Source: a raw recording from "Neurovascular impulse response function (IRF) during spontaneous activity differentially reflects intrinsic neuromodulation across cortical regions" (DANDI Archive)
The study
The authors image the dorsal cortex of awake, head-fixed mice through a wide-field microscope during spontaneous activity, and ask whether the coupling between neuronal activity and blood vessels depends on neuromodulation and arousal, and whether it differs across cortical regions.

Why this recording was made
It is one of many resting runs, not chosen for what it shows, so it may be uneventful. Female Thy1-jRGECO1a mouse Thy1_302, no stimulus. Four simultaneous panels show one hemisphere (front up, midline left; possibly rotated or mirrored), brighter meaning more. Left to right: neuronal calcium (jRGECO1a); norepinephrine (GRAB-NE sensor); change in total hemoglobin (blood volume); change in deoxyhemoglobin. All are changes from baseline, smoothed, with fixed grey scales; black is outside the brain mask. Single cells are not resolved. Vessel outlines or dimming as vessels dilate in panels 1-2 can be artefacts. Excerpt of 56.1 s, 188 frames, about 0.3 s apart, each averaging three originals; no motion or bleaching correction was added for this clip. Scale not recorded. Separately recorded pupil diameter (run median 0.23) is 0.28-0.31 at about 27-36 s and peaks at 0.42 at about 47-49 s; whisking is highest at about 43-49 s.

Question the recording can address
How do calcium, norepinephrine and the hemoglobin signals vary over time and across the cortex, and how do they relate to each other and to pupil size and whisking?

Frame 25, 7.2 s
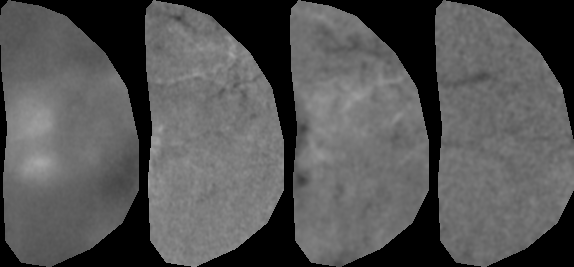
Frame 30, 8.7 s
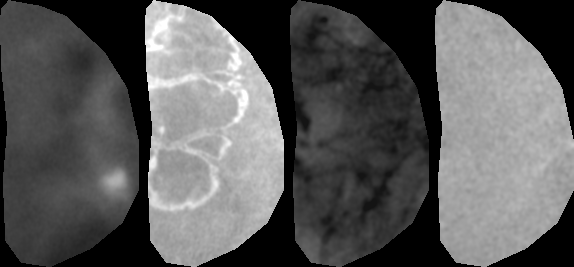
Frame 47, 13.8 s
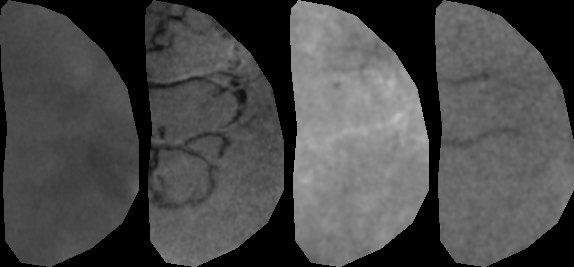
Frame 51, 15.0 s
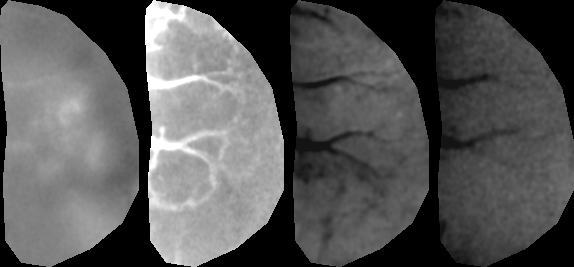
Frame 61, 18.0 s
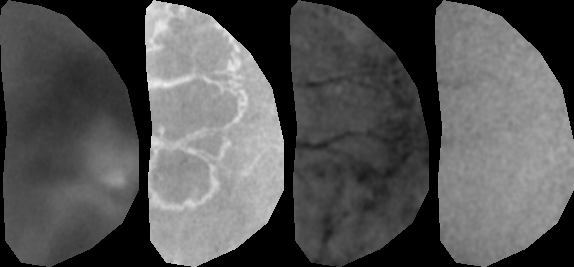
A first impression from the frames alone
A small posterolateral assembly fires mostly while cortical blood volume is falling or at its trough. Seen: the same compact focus lights up at 4.8, 8.7, 18.0, 21.9-22.2, 30.3 (weakly), 35.7 (weakly), 41.4, 51.0 and 53.7-54.0 s. In nearly all of these, total hemoglobin is low or falling across the cortex, and broader lateral-posterior firing at 11.1, 25.2 and 38.1 s also sits near troughs. Exceptions are 32.4 s and 51.6-51.9 s, during refill. The notes treat focus and swing as separate processes. Inference: one intermittent event, such as a sigh, swallow, jaw or postural movement, may both lower blood volume and activate this probably sensory area, or a brainstem rhythm may drive both. Lower absorption could lift calcium broadly, but not readily a compact focus. Visual matching to a 3 s rhythm risks selection bias.

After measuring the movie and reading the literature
A cortical spot fires as blood volume dips
In one awake mouse, a small patch at the back outer edge of the cortex flashes briefly, mostly while blood volume across the cortex is falling or low (21 of 26 flashes in two recordings), and this timing is largely accounted for by the flashes coming just after the rest of the cortex has gone quieter.

First, the limits. The cause proposed by the reader, a sigh, swallow, postural event or brainstem rhythm, cannot be tested here: there is no respiration, muscle or face signal. The best available test came out against needing it.

What is seen. In this mouse a compact posterolateral patch flashes for under about a second. Across the clip and a second run of the same mouse, 21 of 26 automatically detected flashes fall in the trough half of the cortex-wide blood-volume cycle (11 of 14 and 10 of 12; base about one half). The detector settings and location were fixed on the main movie before the second was analysed. The result survives changes of threshold and band and omission of any one event. Exceptions at 10.8, 27.3, 35.4 and 51.9 s are real, and the biggest flash, at 41.4 s, is centred 15 px away.

What goes against a special link. Unsubtracted calcium at the patch has no zero-lag relation to blood volume in either run. Other, mainly medial-posterior, sites are as strongly anticorrelated after surround subtraction (18 and 38 of 399). Most important, broad calcium drops just before 22 of 26 flashes, and frames matched for that time course show most of the same trough preference; the flashes do not significantly exceed them (p=0.18 and 0.11). Weaker controls, matching only on instantaneous calcium or regressing lagged calcium, left some residual locking, clearest in the main movie, so a small extra effect is not excluded.

The simplest account is alternation: broad activity withdraws, blood volume falls, and a sensory patch that is not silenced shows its own bursts. It fits low whisking at high focus signal and published accounts of resting regional fluctuations and of opposite state effects in different sensory areas. That the calcium drop causes the blood dip, and that the patch is barrel or auditory cortex, are inferences.

Could processing have made it? Hemoglobin absorption is too small to make a 4-5% flash, and local blood volume rises relative to the rest afterwards. Surround subtraction exaggerates the negative correlation. Each frame averages three 10 Hz originals, so breathing and especially heartbeat could alias into the blood-volume trace; that would alter its rhythm but would not by itself lock calcium flashes to it (inference, not tested). The excerpts were chosen for pupil variability, and 56 s is short. The claim covers one mouse: other mice had too few compact events, and the three in one movie went the other way. The record does not report it; the paper was not found.

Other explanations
1) One hidden event (sigh, swallow, posture) or a brainstem rhythm lowers HbT and activates the patch: about 13%. The needed test, events against respiration, EMG or face video, cannot be run here. For: residual correlations. Against: trajectory-matched frames give similar locking; whisking is low and image motion not raised, though neither measures breathing.
2) Vascular or oxygen change triggers the patch, or the reverse: about 4%. HbT is already falling before the flash, so the patch starting the dip is unlikely; the other direction is untested.
3) Processing or selection: about 8%. Absorption bound under 0.1% dF/F against about 4.7%. Surround subtraction inflates the negative correlation, and foci show best when the background is dark.
4) Chance: about 5%. One mouse, two 56 s excerpts, autocorrelated signals, many statistics.

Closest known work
Nearest: PMC10592480 (opened): Thy1-jRGECO1a calcium plus hemoglobin in awake mice; rest brings regional calcium fluctuations without discernible sensory or motor cause, and the paper cites movement damping of auditory and barrel cortex. Differs: emphasis on anterior lateral frontal cortex, 10 s windows, HbT low-passed at 0.25 Hz. Left as new: only the description of one posterolateral spot's brief events and their HbT phase in one mouse.
PMC5883328 (opened): running depolarizes limb sensorimotor cortex and hyperpolarizes barrel cortex; auditory cortex depolarizes then hyperpolarizes. Same: areas change in opposite directions with state. Differs: voltage, locomotion, no compact events or HbT phase.
PMC4922613 (opened): global blood-volume component tracks pupil, separable from local activity; no focal site.
PMC8802326 (opened): review; fidgets, sighs and swallowing can drive cortical or vascular signals.
PMC6893036 (opened): respiration changes oxygenation independently of neural activity.
PMC11177117 (opened): a jRGECO1a/GRAB-ACh system; passages read describe correction of the green sensor only.
PMC7758068 (abstract only): sleep-related blood-volume oscillations.

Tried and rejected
Absorption: too small. Image motion: not raised at events (p 0.54-0.99); a proxy only. Norepinephrine: the NE panel rises at events but mirrors HbT and vessel outlines, so not counted. Site specificity: my first comparison used six chosen sites, five positively correlated and one near zero at zero lag (though -0.36 at 0.9 s); the full grid shows the focus is not unique, so I dropped that claim. In the second run one chosen site, (40,118), also had a negative link after removing global calcium (-0.32, p=0.005). Sparing of the homologous region in other mice: significant in 1 of 4 movies of other mice (rec_16124005), others p=0.066-0.34; not claimed. Checks failed on a shape error and were repeated as 22 and 23. A check output was truncated for the last movie.

